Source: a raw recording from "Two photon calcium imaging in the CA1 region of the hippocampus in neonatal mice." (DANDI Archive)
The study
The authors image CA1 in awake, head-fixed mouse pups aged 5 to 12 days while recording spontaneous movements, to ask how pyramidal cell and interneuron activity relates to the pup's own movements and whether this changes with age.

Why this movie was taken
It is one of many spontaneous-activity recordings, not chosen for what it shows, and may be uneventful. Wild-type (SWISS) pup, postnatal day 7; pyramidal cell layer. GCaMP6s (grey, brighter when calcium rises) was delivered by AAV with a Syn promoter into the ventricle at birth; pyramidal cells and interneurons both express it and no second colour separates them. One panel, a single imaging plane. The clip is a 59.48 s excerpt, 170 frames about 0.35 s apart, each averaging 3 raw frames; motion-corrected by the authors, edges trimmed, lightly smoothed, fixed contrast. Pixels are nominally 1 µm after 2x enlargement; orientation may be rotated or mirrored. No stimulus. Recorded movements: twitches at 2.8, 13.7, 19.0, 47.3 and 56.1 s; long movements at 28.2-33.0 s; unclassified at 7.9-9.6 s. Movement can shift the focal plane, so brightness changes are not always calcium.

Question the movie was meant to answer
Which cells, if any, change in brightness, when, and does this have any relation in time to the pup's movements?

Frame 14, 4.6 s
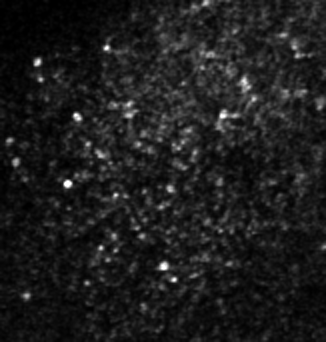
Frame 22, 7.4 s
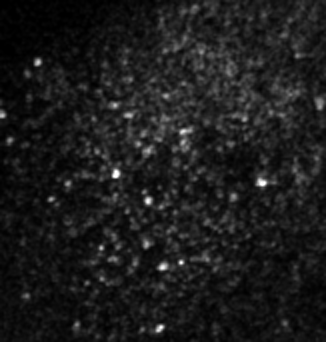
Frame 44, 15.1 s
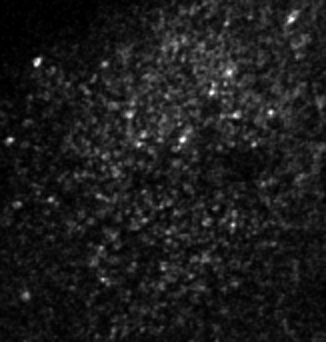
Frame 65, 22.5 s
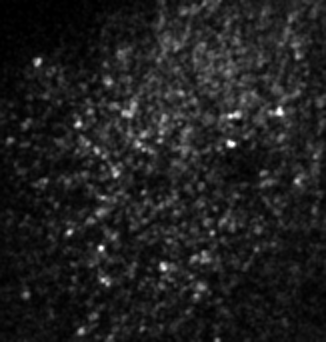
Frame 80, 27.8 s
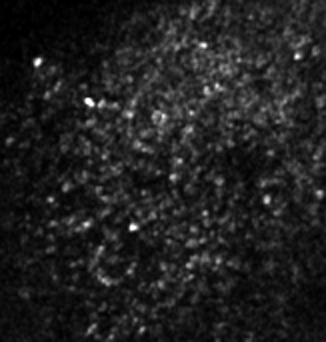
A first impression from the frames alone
The same lower-layer neuron fires after three twitches yet stays inconspicuous in both largest bursts. Seen: a bright soma appears at the same place at 4.6-7.4 s, again at 20.1-22.5 s and again at 48.9-50.7 s, fading over seconds each time. These follow the 2.8, 19.0 and 47.3 s twitches. It does not stand out at 15.1 s or 57.7 s, nor in the sampled frames of the two largest bursts (28.5-31.0 s and 42.2-46.1 s), when most other activity occurs. The notes describe the individual events but do not link them to one cell. Inference: it may receive input from a body part moved in some twitches, or belong to a sensory-driven subset distinct from the burst-generating network. Three coincidences among several hundred cells can also arise by chance.

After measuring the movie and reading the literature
Neuron that fired after twitches, probably by chance
In a week-old mouse pup, one hippocampal neuron lit up three times in a minute, each time one to two seconds after a twitch, and skipped the two biggest bursts, but in a second one-minute clip the same neuron answered neither twitch, so the link is probably chance.

In week-old mice the hippocampus is often active after the pup moves. The first reader noticed one CA1 neuron that seemed to follow twitches yet ignore the largest bursts, and asked if it belongs to a body-driven subset. The decisive tests, the whole session and the limb moved in each twitch, cannot be run here.

What is seen is correct. In this clip the neuron has three large calcium transients, each about 1-2 s after a twitch; it answers 3 of 5 twitches. It has no event in the bursts at 27-34 and 41.5-46.5 s, and the slight rise there is background, not soma. The surround stays flat and residual shift is at most 0.2 px, so this is calcium, not focus. Frame averaging cannot make such events, but a one-minute excerpt can make a coincidence.

The interpretation is not supported. A second clip of the same pup shows the same field, and the patch around the cell matches with r=0.93. There the neuron fires twice and answers 0 of 2 twitches. In total it answers 3 of 7, and 2 of its 5 events have no recorded twitch before them. P is 0.023 in the first clip and 0.030 in both, before allowing for the roughly 480 cells searched. Shuffling cell identities among real population events gives 1.1 cells with this purely post-twitch pattern; one is found. Cells answering two or more twitches in the first clip do not do so significantly more in the second once activity is matched (36 cells, P=0.13).

Some measurements go the other way. Nine cells answer three or more twitches where shuffling predicts 4.9 (P=0.043). The neuron misses every large burst in both clips (P=0.05 with the widest definition). At the strictest detection threshold, two cells combine three answered twitches with no burst event against 0.25 expected (P=0.03), and 5 of 38 active cells avoid bursts against 2.1 expected under one definition (P=0.047). At the standard threshold neither excess is present (P=0.21; 7 of 141 cells against 9.2). None of these is corrected for the number of tests.

Missing bursts is not unusual: 6 of 70 three-event cells miss both here, and published neonatal imaging finds each neuron in about a tenth of bursts. The delay is long beside the 188 ms mean for evoked sharp waves in rat pups.

I infer a sparsely active neuron joining smaller population events, some of which follow twitches. The source paper already reports that population response. A mild twitch bias, cell type, inhibition and separate inputs remain untested.

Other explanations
1. A neuron weakly biased to the ordinary post-twitch population event (about 14%). For: the excess of cells answering three or more twitches (9; population-shift 1.4 expected, P=0.026; identity-shuffle 4.9, P=0.043). Against: 0 of 2 twitches in 705, and no significant activity-matched transfer between clips.
2. A limb- or sensory-driven neuron separate from the burst network (about 6%). For: three clean post-twitch events and none in large bursts. Against: 0 of 2 in 705, 2 of 5 events without a recorded twitch, latency of about 0.7-1.8 s against a 188 ms mean for evoked early sharp waves (calcium sampled at 0.35 s), and its 29.2 s event starts with a moderate population event. Limb identity untested.
3. A neuron held out of large bursts by inhibition or weak input (about 4%). For: no onset in the two main bursts or in 705 at 3-12 and 33-37 s. P for its five events is 0.12 if only 8-12 s counts in 705, 0.075 with 3-12 s and 0.050 with both. At 8 SD, 5 of 38 cells with five or more events avoid the bursts against 2.1 expected, P=0.047. Against: at 5 SD there is no excess (13, 7 and 4 of 141 cells against 19.1, 9.2 and 4.6 expected under the three definitions). Inhibition untested.
4. Focus, motion or processing artefact (below 1%): shift at most 0.2 px, flat surround, decay over seconds.
The high resting brightness (6th of 478) fits strong expression or an interneuron; cell type untested.

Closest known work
Nearest: PMC9363116 (opened, passages), the source paper. Same: CA1 activation after twitches before P9, per-cell movement association by caption. Differs: no single cell responding to some twitches while missing large bursts in the passages read.
PMC9762703 (opened, passages): neonatal mouse CA1 two-photon imaging; each neuron joins about 10% of network bursts at P4 and 14% at P11, with near-random recruitment at P11 and more repeated motifs at P4. Same: missing several bursts is usual. Differs: mostly under nitrous oxide; no twitch locking per cell in the passages read.
PMC10217913 (opened, abstract passage): somatosensory stimulation evokes early sharp waves in about 33% of trials at a mean 188 ms in anaesthetised rat pups. Same: intermittent response. Differs: field and multiunit recording, shorter delay.
PMC7438055 (opened, passages): transient-detection tool; no twitch result in the passages read.
PMC11082381 (abstract in search only, not opened): entorhinal drive of early sharp waves.
Left as new: only the description of this one cell.

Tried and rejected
A first trace in 705 at y=300 used a mistaken -4 px correction and mixed in a neighbour, giving a false event at 5.3 s; a check places the cell at (305,125) and the event in the neighbour at (298,120).
Mirrored and rotated alignments of 705 were rejected (r at most 0.10 against 0.75).
My first report counted only 8-12 s as the large burst in 705. By onset counts 3-7 s and 33-37 s are as large, so a check adds them; this lowers P for burst avoidance from 0.12 to 0.05.
Sign-inverted traces give many detections (723 against 884 real). Most (742 of 808 in the full cell set) fall within 4.2 s after a real onset, so they mainly mark decay and are not a clean null; 66 of 808 remain unexplained and cell counts stay approximate. Candidate regions may split or merge cells.
Processing: each frame averages 3 raw frames, which limits onset timing to about 0.35 s but cannot create events lasting seconds. Display clipping flattens peaks only. Single-plane imaging cannot tell two overlapping cells apart. Excerpting matters most: one minute of a session can yield a 3-of-3 coincidence.

